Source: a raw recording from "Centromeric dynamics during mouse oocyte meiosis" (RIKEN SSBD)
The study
Confocal time-lapses of mouse oocytes on SUMO, PIAS ligases, Sgo2 and PP2A at centromeres, and on centromeric cohesion.

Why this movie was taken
It is one of several recordings of oocytes expressing dominant-negative PIAS tethered to kinetochores through a Rec8 fragment joined to CENP-C. By its name, the fragment here is the cleavable one; companion movies use a non-cleavable version (nc). Nobody chose this recording for what it shows. Left panel: fluorescence, a maximum projection of 10 planes 2.6 µm apart; green is mNeonGreen on the fusion, magenta is H2B-mCherry (chromosomes). Right panel: transmitted light, middle plane only. 147 frames about 6.02 min apart, 0 to 879 min; 0.119 µm per pixel, field 30 µm. The stage at the first frame is not recorded, and no treatment time is given. Twenty frames are missing and black. Whole-field jumps are probably the microscope re-centring. Images are smoothed, gamma 0.8, with one fixed contrast per channel, so a weak channel can show mostly background; bleaching is uncorrected. The projection hides depth.

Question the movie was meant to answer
Where is the tethered fusion over time, and how do the chromosomes behave in an oocyte expressing it?

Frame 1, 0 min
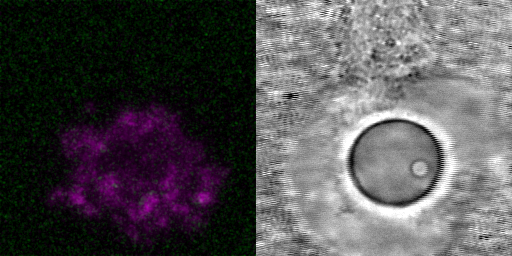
The oocyte is still in prophase I, with an intact germinal vesicle; whether it has already been released from arrest is not recorded. In transmitted light, smooth nucleoplasm surrounds a dense, round nucleolus about 11 µm wide with one small vacuole. H2B-mCherry marks diffuse chromatin patches around and over a dimmer centre that matches the nucleolus, with no separate condensed bivalents yet.

Normally, the envelope breaks down on resumption, 20 bivalents condense, and a spindle bi-orients them. Separase then cleaves Rec8 cohesin along the arms, so homologues separate and a polar body forms. Sgo2 recruits PP2A to keep centromeric Rec8 dephosphorylated and uncleavable, holding sister chromatids together until meiosis II.

PIAS ligases attach SUMO to target proteins. Here a dominant-negative PIAS is anchored through CENP-C at kinetochores to disturb that local SUMOylation, probably testing whether it tunes Sgo2–PP2A and cohesion. The Rec8 linker should let separase cut the tether at anaphase I. By the order in its name (mNeonGreen-PIAS-Rec8f-CENP-C), mNeonGreen sits with PIAS beyond the cut, so cleavage should release both and dim the kinetochores.

For now the fusion is barely detectable: a few faint mNeonGreen specks lie on chromatin, some beside its brighter patches, and could be centromeres, but they scarcely exceed noise. Expression may be low or still building.

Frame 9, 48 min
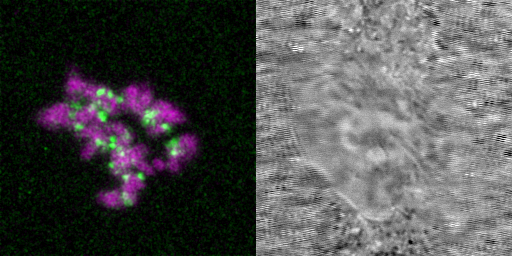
The oocyte has resumed meiosis, and its germinal vesicle has broken down. The nucleolus is still round at 18 min, shrunken and ragged at 24, and gone as a round body by 30, when the sharp nuclear boundary is also lost. Cdk1 activity probably drives both.

Chromatin splits into clumps from 24 min, then condenses into brighter, crowded masses, probably bivalents not yet individually resolved.

The fusion is at background at 24 min, appears as weak foci at 30 and forms many bright ones by 36, often at chromosome edges or ends, as expected for kinetochores on telocentric mouse chromosomes. A companion oocyte with the same fusion breaks down later, at about 59 min, and its foci too appear only just afterwards, so breakdown rather than recording time seems to set the rise. This suggests recruitment more than slow expression: perhaps a cytoplasmic pool gains access, or Cdk1 strengthens CENP-C binding. Compaction and new synthesis could contribute. The tether is in place well before anaphase; its effect on SUMOylation is not visible.

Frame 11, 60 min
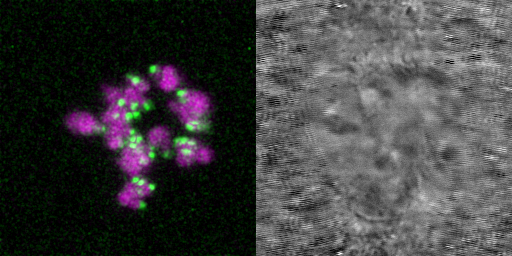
The oocyte is in early prometaphase I, and its chromosomes are becoming separate bodies. The crowded H2B-mCherry masses of 48 min shorten and round up by 60 min into smoother lumps with gaps between them, as expected if condensin keeps compacting bivalents under high Cdk1, though overlap in the projection still prevents counting 20.

The fusion sharpens into compact, brighter foci, many now standing out from the chromatin edge as kinetochores should. Tighter centromeres, further loading, or both could explain this.

The chromosomes open into an irregular ring around a chromatin-poor centre, and many foci, though not all, lie on its inner side. In other mouse oocytes, microtubules growing after breakdown form a central ball that gathers chromosomes around it. Early microtubule capture is therefore a plausible guess, but tubulin is unlabelled, and part of the hollow was already there at 48 min, perhaps left from chromatin around the nucleolus. No plate or consistent bi-orientation is visible yet.

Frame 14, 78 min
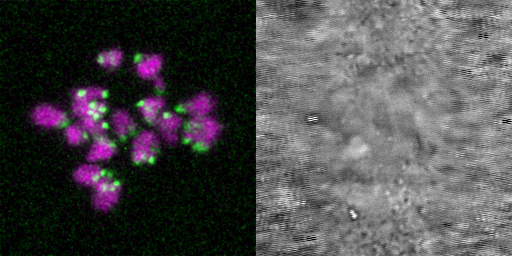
The oocyte is still in prometaphase I, and its bivalents are individualising and dispersing. The cluster widens from about 17 to 22 µm, and H2B-mCherry masses that were fused at 60 min part into rounded bodies, although some still overlap. Continued condensin-driven compaction and pushing or sliding along growing microtubules are plausible causes. Turning of the cluster in the projection could add to the apparent spread.

The ring does not last: its centre is still open at 66 min, but several chromosomes lie there by 78. The inward bias of kinetochores is now mixed too, which weakens my central microtubule-ball reading, though chromosomes at other depths may be filling the gap.

From 72 min, a thin chromatin strand extends from one peripheral chromosome toward a faint mNeonGreen focus, while a brighter focus sits on the opposite side. This could be a bivalent stretched by early kinetochore pulling, or an overlapping neighbour.

The fusion stays concentrated in kinetochore-like foci, with no sign of release. There is still no plate.

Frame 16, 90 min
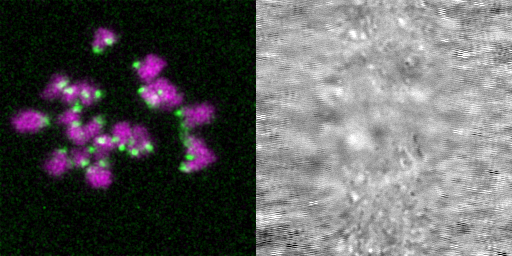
The oocyte remains in prometaphase I, and its outer bivalents are now ordered more clearly, with kinetochores facing inward and arms outward. The fusion marks the inner side of the most outlying chromosomes by 90 min, including those at both lateral edges, and a chromatin-poor gap reopens as the central bodies shift toward one side. This partly restores the central microtubule-ball reading I weakened at 78 min: kinetochores probably engage central microtubules while arms are pushed outward, although tubulin is unlabelled and some inner foci face other ways.

Several bivalents show all their visible foci on one side, so they are not evidently bi-oriented, and there is no plate.

The chromatin strand has shortened by 84 min and is no longer distinct at 90, so it was either a transient stretch or overlap. By 90 min a faint trail of fusion signal links two neighbouring chromosomes; this could be a stretched centromere, or foci blurred by movement or overlap. Elsewhere the tether stays in compact foci, with no sign of release.

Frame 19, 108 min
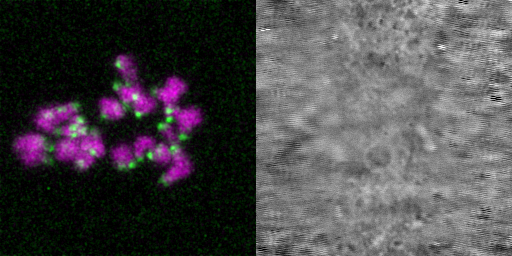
The oocyte is still in prometaphase I, but its scattered bivalents are being drawn back together. The most isolated chromosome joins the main group, moving little relative to its neighbours until 96 min and then closing about 2 µm by 102, with a fusion focus at its inward tip. A kinetochore leading the arms fits microtubule capture and pulling by a motor or shortening fibre, although tubulin is unlabelled and rotation in depth could mimic part of this. By 108 min it looks elongated, with a focus near its outer end and another toward the group; this could be early bi-orientation, but overlap is possible.

The cluster narrows from about 19 to 15 µm along one axis, as two subgroups form: a crowded one with kinetochores gathered among its chromosomes, and a ring around a gap. Some lower kinetochores face outward, so no single organising centre is evident, and there is no plate.

The fusion trail at 90 min gives way to separate foci by 96, favouring blur or overlap over a lasting stretched centromere. The tether remains at kinetochores.

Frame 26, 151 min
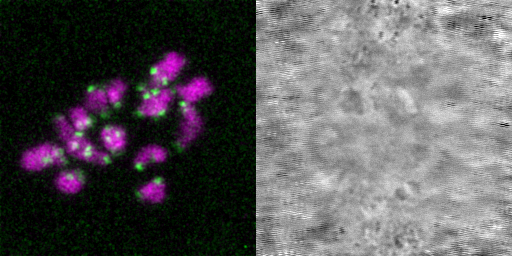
The oocyte is still in prometaphase I about two hours after breakdown, and its bivalents are rearranging without yet forming a plate. The two subgroups of 108 min become one oblique, elongated array by 132, and its bodies separate further by 151, when gaps lie between most neighbours. Most outermost chromosomes keep their fusion foci inward and arms outward. In other mouse oocytes, chromosomes form such a belt on the growing spindle's surface; that is a possible reading here, with tubulin unlabelled.

A few bivalents may be starting to bi-orient: one rounded body has foci on opposite sides at 132 and 138, and one long, dim body has foci at both ends by 151, about 5 µm apart. Overlap could mimic either.

The once-isolated chromosome swings its focus to its inward base, drifts outward by 120, then returns by 138, suggesting unstable attachment. This undermines the early bi-orientation I suggested at 108.

The tether stays at kinetochores, as expected if separase is still inactive.

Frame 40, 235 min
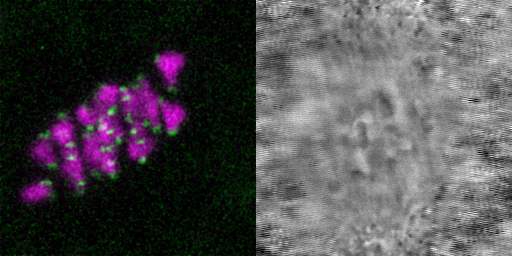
The oocyte moves into late prometaphase I, and most bivalents congress into a loose, oblique belt. Until 205 min they stay scattered, but several lengthen and carry fusion foci at both ends. The long, dim body seen at 151 keeps this form at 181, supporting early bi-orientation. Between 205 and 223 they gather quickly, narrowing the array's short dimension from about 15 to 10 µm by 235; a turn in depth could exaggerate this.

Many bivalents now lie side by side, stretched across the belt with foci near opposite ends, as expected when homologous kinetochores are pulled toward opposite poles while arm cohesion resists. The unlabelled spindle therefore probably runs along their shared axis.

Alignment is incomplete: some bivalents sit end to end across the belt. One chromosome beyond its lower end shows foci only on its group-facing side, so it may still be mono-oriented.

Tethered foci persist, but fusion signal relative to H2B has fallen by about half since 72 min while H2B stays steady. Bleaching or turnover is likelier than cleavage, because oocytes with the non-cleavable fragment dim similarly over this period. Homologues have not visibly separated, so there is no evidence of separase activity.

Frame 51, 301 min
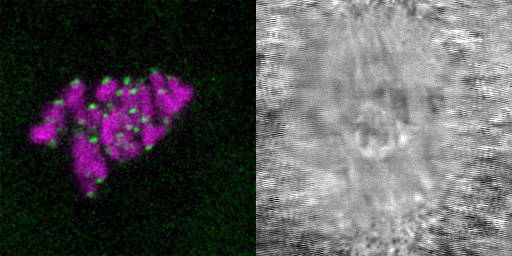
The oocyte remains in late prometaphase I, about four and a half hours after breakdown, still gathering stragglers. The upper outlier closes roughly 1.5 µm on its neighbour between 259 and 265 min. The lower mono-orientation candidate moves back beside the belt's end more gradually, and by 301 the array's length has fallen from about 25 to 20 µm, though turning may contribute.

Stretched bivalents persist; one slim bar at 265 min spans about 6 µm with fusion foci at both ends, supporting opposed kinetochore pulling against intact arm cohesion. By 301 faint striations run across the belt through smooth cytoplasm in transmitted light, probably spindle fibres, consistent with the axis I inferred at 235.

Congression is incomplete: from 247 onward an elongated body projects beyond the belt with foci near both ends, perhaps an off-centre bi-oriented bivalent or two overlapping ones. A gap evident at 259 fills by 301, suggesting continued rearrangement or tilt.

The tether stays at kinetochores, and homologues remain joined.

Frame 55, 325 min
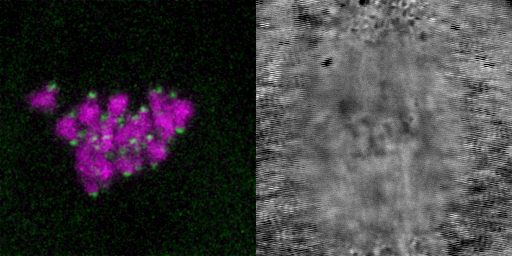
The oocyte is still in late prometaphase I, and its alignment is reversible: one chromosome leaves the belt while others rejoin it. The body at the belt's far end still touches its neighbour at 313 min, with weak fusion foci on both poleward and belt-facing sides. By 325 it lies clear, shifted about 2 µm roughly along the inferred spindle axis, with its visible focus on the poleward side. Losing attachment to the opposite pole would explain this, making it a mono-oriented bivalent. It could instead be a homologue that separated early, since its partner cannot be traced, and rotation in depth could exaggerate the move.

At the opposite end, a bivalent at 313 spans about 6 µm with a thin, fusion-tipped extension, then shortens by 325, as expected when pericentromeric chromatin yields to fluctuating tension. The chromosome beside it, isolated at 307–313, rejoins the belt.

The tether persists at kinetochores, and there is no coordinated homologue separation, so separase is probably still restrained.

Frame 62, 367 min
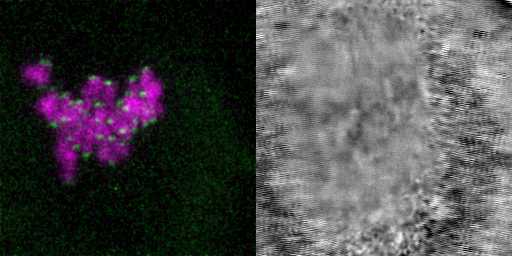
The oocyte remains in late prometaphase I, about 5.6 hours after breakdown, with bivalents still moving along the inferred spindle axis instead of settling into a plate. At 331–337 min two bivalents stray poleward from the belt, then are back at its edge by 349. Such reversible excursions suggest that kinetochores are losing or rebalancing attachments, while arm cohesion still holds most homologues together.

The outlier drifts farther out until about 355, then comes back by roughly 1.5 µm by 367 without rejoining. At 337 and 367 it carries fusion foci on both its poleward and belt-facing sides. This favours an intact bivalent over the early-separated homologue I considered at 325, though split sister kinetochores could look similar.

By 367 a slim body projects about 5 µm from the opposite side, probably a stretched bivalent or one being pulled out.

From 355 a curved edge enters transmitted light, possibly the oocyte surface; spindle migration toward the cortex or a field shift could explain it.

The tether stays in kinetochore foci, with no anaphase.

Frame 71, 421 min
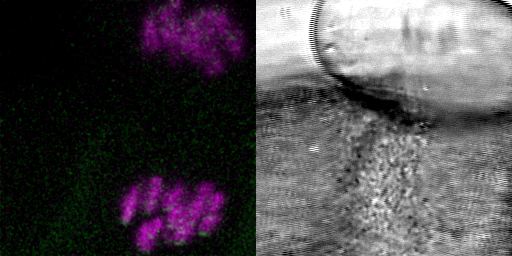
The oocyte goes through anaphase I and begins extruding its first polar body, so separase has almost certainly been activated about 6.4 hours after breakdown. The outlying chromosome nears the belt at 385 min and rejoins it by 391–397, favouring the intact bivalent reading. The belt is still ragged at 409, with bivalents joined. At 415 homologues are caught separating: two sets lie about 11 µm apart, arms trailing, with one chromatin body alone between them. It may be a lagging chromosome or a late-parting arm. By 421 the sets are about 20 µm apart, one inside a clear, rounded body beyond a dark cleft, the other in granular oocyte cytoplasm, and nothing is visible between them, so the straggler has probably joined a set.

At 415 fusion foci still mark the poleward faces of both sets, where kinetochores should lead, and are almost as bright relative to H2B as at 409. They then dim to about two-thirds by 421, after arm cohesion has already been lost. This fits separase cutting part of the Rec8 linker, releasing mNeonGreen with PIAS, though depth could contribute. Many foci remain, so the loss is partial; it adds to the slow decline that began in prometaphase.

The oocyte's chromosomes are short rods, probably dyads, but sister cohesion cannot be judged here.

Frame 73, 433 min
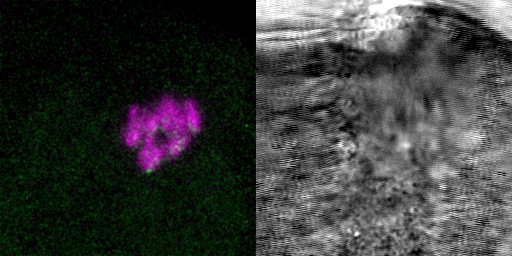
The oocyte is in telophase I, and its retained chromosomes are gathering into a tighter mass without dispersing into a nucleus. The two chromatin groups keep a gap of about 12 µm between 421 and 427 min, so anaphase movement had essentially ended; the polar-body set then leaves the shifted field. The oocyte's rods first remain partly separate, then crowd together by 433, and the group narrows from about 12 to 9 µm across, forming a ring around a small chromatin-poor hole. Converging kinetochore fibres or chromosome adhesion at mitotic exit could cause this, although tilt may contribute. In other mouse oocytes, chromosomes stay condensed as they pass directly into meiosis II.

The fusion dims a little further but is not lost: foci remain around the ring, the clearest at the tip facing away from the polar body, at just over half their pre-anaphase brightness relative to H2B. Two companion oocytes with the non-cleavable fragment lose less at this step, which supports partial cleavage, with much of the tether uncut or retained. Faint diffuse signal fills the cytoplasm, but cannot be identified as released fragment.

Faint streaks along the division axis over and above the chromosomes may be remaining spindle fibres.

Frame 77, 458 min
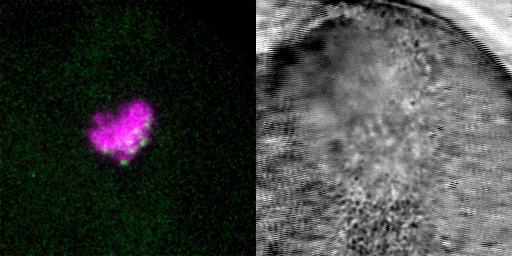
The oocyte's retained chromosomes finish crowding into one compact telophase I mass, and no nucleus forms around them. Between 433 and 446 min the group contracts from about 9 to 8 µm and its central hole closes, then its size barely changes through 458. Individual rods can no longer be resolved in the brighter H2B-mCherry mass. Chromosomes probably adhere and are drawn together as Cdk1 activity falls, though stacking in depth could add to both the closure and the brightness.

Most resolved fusion foci lie along the margin facing away from the polar body side, while the opposite margin is notched. This suggests clustered kinetochores near the inner spindle pole with arms trailing toward the midzone. Foci fade at 452 and look clearer at 458, a flicker too small to show reloading; residual tether remains likeliest.

Smooth cytoplasm persists between chromosomes and cortex, with granular cytoplasm beyond the kinetochore side, probably organelles excluded by remaining spindle. No meiosis II spindle or plate is evident.

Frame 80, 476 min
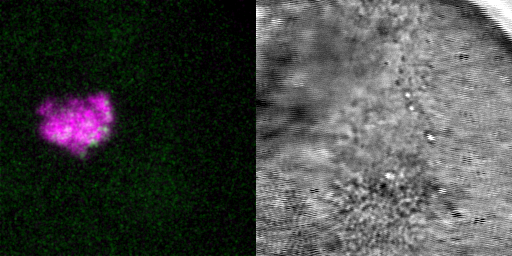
The oocyte's retained chromosomes stop contracting and begin to loosen slightly, about an hour after anaphase I, with no nucleus forming around them. Between 458 and 476 min the mass widens from about 8 to 9 µm. Its notch opens into a broader, lobed edge by 470, and H2B-mCherry becomes a little less uniformly bright. Cdk1 rising again as a meiosis II spindle begins to form could let adhered dyads part, but individual rods remain unresolved and a tilt could produce the same widening.

The mass also shifts several micrometres sideways, and it does so relative to the visible arc of the oocyte surface as well, so re-centring alone is unlikely. Chromosomes and remaining spindle may move together beneath the cortex, or the oocyte may roll; the granular texture in transmitted light is no guide, because its sharp strip stays fixed in the field.

Fusion foci still line mainly the margin away from the polar body side and remain distinct. The tip focus fades while others remain, so clustered kinetochores probably keep their polarity. Foci and H2B brighten together in the crowded mass, so there is no clear sign of reloading. There is no meiosis II plate.

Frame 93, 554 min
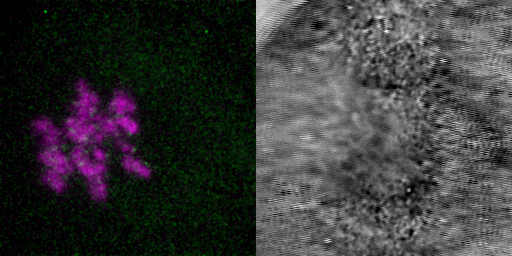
The oocyte has entered prometaphase II: its retained chromosomes separate while still condensed, without a visible nucleus between divisions. The mass is still compact and about 9 µm wide at 488 min, loosens at 494, and has broken into rods and lumps by 506; at 518 these spread over more than 20 µm, partly beyond the field. Rising Cdk1 activity and new microtubules probably drive this, supporting the loosening read at 476. By 530 the array has regathered to about 14 µm, and it stays near that size through 554, with rods projecting outward and no plate.

At 518 an isolated chromosome carries its fusion focus on its group-facing end, and later several rods have inner foci. Kinetochores therefore probably engage central microtubules while arms point outward, replacing the one-sided telophase polarity. Smooth cytoplasm around the array fits a spindle region, although tubulin is unlabelled.

Fusion foci are weak, so the tether has not visibly reloaded. Most bodies isolated between 518 and 536 each hold about 5% of the H2B signal, the share expected of one of 20 dyads, and one is V-shaped at 536. At least these chromosomes therefore probably keep sister cohesion. A smaller one at 524 holds only about half that, and overlap prevents a full count.

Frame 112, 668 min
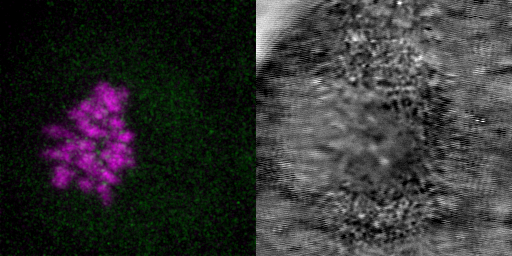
The oocyte is still in prometaphase II about four hours after anaphase I, gathering its chromosomes without aligning them on a plate. Single small bodies repeatedly stray on one flank: one at 560–566 min, then two at 614, one of them several micrometres out. By 626 none is detached, so they were probably drawn in, though recording gaps prevent tracing. The 614–620 strays each hold only about 2% of the H2B signal, nearer the share of one chromatid than of a dyad (5%), but signal lost between focal planes could make a dyad look smaller. The array narrows from about 14 to 11 µm between 554 and 668 while staying about 14 µm long. Between 650 and 668 it closes several gaps, though stacking in depth could mimic this.

Smooth cytoplasm flanked by granular cytoplasm now surrounds much of the array. This fits a growing meiosis II spindle running roughly across the array's long side; fine horizontal lines there are partly optical and do not by themselves show fibres. Rods still project outward on one flank, so attachments are probably incomplete.

A few weak fusion foci persist among the chromosomes, with no reloading. Sister pairs cannot be resolved within the array, so the missing plate could reflect slow congression or lost cohesion leaving some chromatids unable to bi-orient.

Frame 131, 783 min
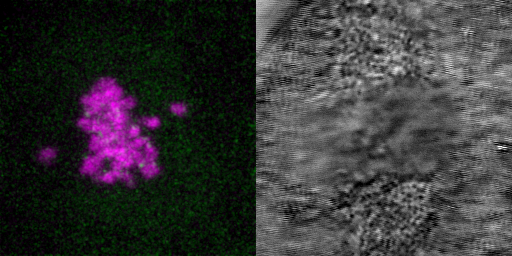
The oocyte is in late prometaphase II, gathering most of its chromosomes into a broad, irregular plate while a few stay outside it. From 686 min rods turn roughly parallel to the axis inferred at 668, and at 747 several fusion foci lie in the middle with arms extending both ways. This is plausible for dyads held near their centromeres with arms splayed. By 783 these rods crowd into a belt about 10 by 13 µm, across a wider, smooth zone that is probably the spindle.

Small bodies appear beside the belt, on one side at 680–686, 722 and 747, and on both sides by 777. By 783 one lies about 4 µm out on each side, with another nearer, each only about 2 µm across. The detached ones measured hold about 1.5–2.3% of the H2B signal, close to the 2.5% expected of one chromatid and about half the share of a dyad. Their size and two-sided scatter make prematurely separated chromatids more likely than before, implying weakened centromeric cohesion. Dyads seen end-on, mono-oriented or lying between focal planes remain possible, and the bodies cannot be traced between frames.

Residual fusion foci stay weak, so the tether has not visibly reloaded. Most chromatin remains in the belt, with no coordinated anaphase II.

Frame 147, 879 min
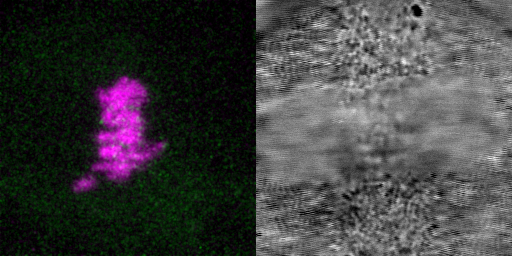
The oocyte reaches a metaphase II-like state by the last frame, with most chromosomes aligned on a compact plate. The belt's core narrows from about 10 to 6 µm while staying about 12 µm long, mostly after 831 min, as rods align along the smooth spindle zone. This fits kinetochore-fibre tension and polar ejection forces, with microtubules unlabelled.

The outliers are mobile: they lie on both sides through 831, sit close to the belt by 849, and none is clearly detached at 867–873. At 879 one small body stands off again, and another projects about 2 µm from the plate with a weak fusion focus at its tip, probably a kinetochore pulled poleward. Such returns and departures fit mono-oriented dyads still changing attachments, but single chromatids can also align and slip. The H2B share does not decide it: bodies through 825 mostly hold about 2–2.7%, near one chromatid, but those at 831 and 879 hold 3–4%, between a chromatid and a dyad. Cohesion remains unresolved.

Residual foci stay weak but above noise, with no reloading. No anaphase II occurs, consistent with the arrest expected in unfertilised mouse eggs, but the recording ends too soon to establish it.

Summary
The oocyte resumes meiosis, dismantling its germinal vesicle and nucleolus by 30 min, and H2B-marked chromatin condenses into bivalents. The fusion concentrates at kinetochore-like foci by 36 min. Early kinetochores often face inward with arms outward (90–151 min), probably around microtubules, which are unlabelled. Bivalents then stretch and gather into a belt by 235 min, as expected when opposed kinetochore pulling works against arm cohesion. Individual chromosomes still leave and return until about 391 min.

Anaphase I is caught at 415 min: homologues separate with one chromatin body briefly between the sets, and a polar body forms by 421. Foci dim by roughly 40% relative to H2B between 409 and 433, probably through partial separase cleavage. The retained chromosomes crowd into one mass by 458 min without a visible nucleus, loosen by 476 and scatter while condensed by 506. They regather slowly, with small outliers recurring beside the array (560–831 min), and form a compact, metaphase II-like plate by 879. No anaphase II occurs, although recording stops too soon to establish arrest.

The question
The movie answers this partly. Fusion location is clear: barely detectable at 0 min, at kinetochore-like foci from 36 min through anaphase (108, 325 and 415 show this well), then in dimmer foci that persist to the end (476, 879). Most of the fading precedes anaphase: fusion relative to H2B falls about 70% between 72 and 409 min, probably by bleaching or turnover, since it also falls steeply with the non-cleavable fragment. CENP-C localisation is inferred, because no kinetochore marker is present.

Chromosome behaviour is also clear: unstable but eventual alignment, anaphase I with one transient straggler, and late meiosis II alignment with outliers. Whether the dominant-negative PIAS causes any of this is not answered, because no oocyte without it was compared and SUMO, Sgo2 and PP2A are unseen. Sister cohesion is unresolved: most chromosomes isolated at 518–536 min hold a dyad's share of H2B (about 5%), while most later outliers hold about 1.5–2.7%, closer to single chromatids, with depth a caveat.

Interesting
1. Kinetochores gain fusion abruptly around envelope breakdown (30–36 min), and a companion oocyte that breaks down later gains it later. Recruitment of a cytoplasmic pool or Cdk1-strengthened binding is moderately likely; continuing synthesis could contribute. Block Cdk1 or translation, and photobleach foci before and after breakdown.

2. Only part of the cleavable fusion leaves at anaphase I, and foci are still bright at 415 when homologues have already parted. Two non-cleavable companions lose less (about 10–15% across separation), so partial cleavage is likely. The remainder may be protected like nearby centromeric Rec8, or cut too slowly; which is a guess. Compare a cleavable tether without PIAS, with and without Sgo2 depletion, and score sister pairs in meiosis II spreads.

3. One bivalent leaves the belt by 325 min and rejoins by 391–397, about 20 min before homologues are seen separating. The spindle checkpoint may have waited for it, but one event gives low confidence, and the meiosis I checkpoint in mouse oocytes responds only weakly to a few misaligned chromosomes [PMC3898714]. Image Mad2, tubulin and securin in many oocytes, with and without Mps1 inhibition.

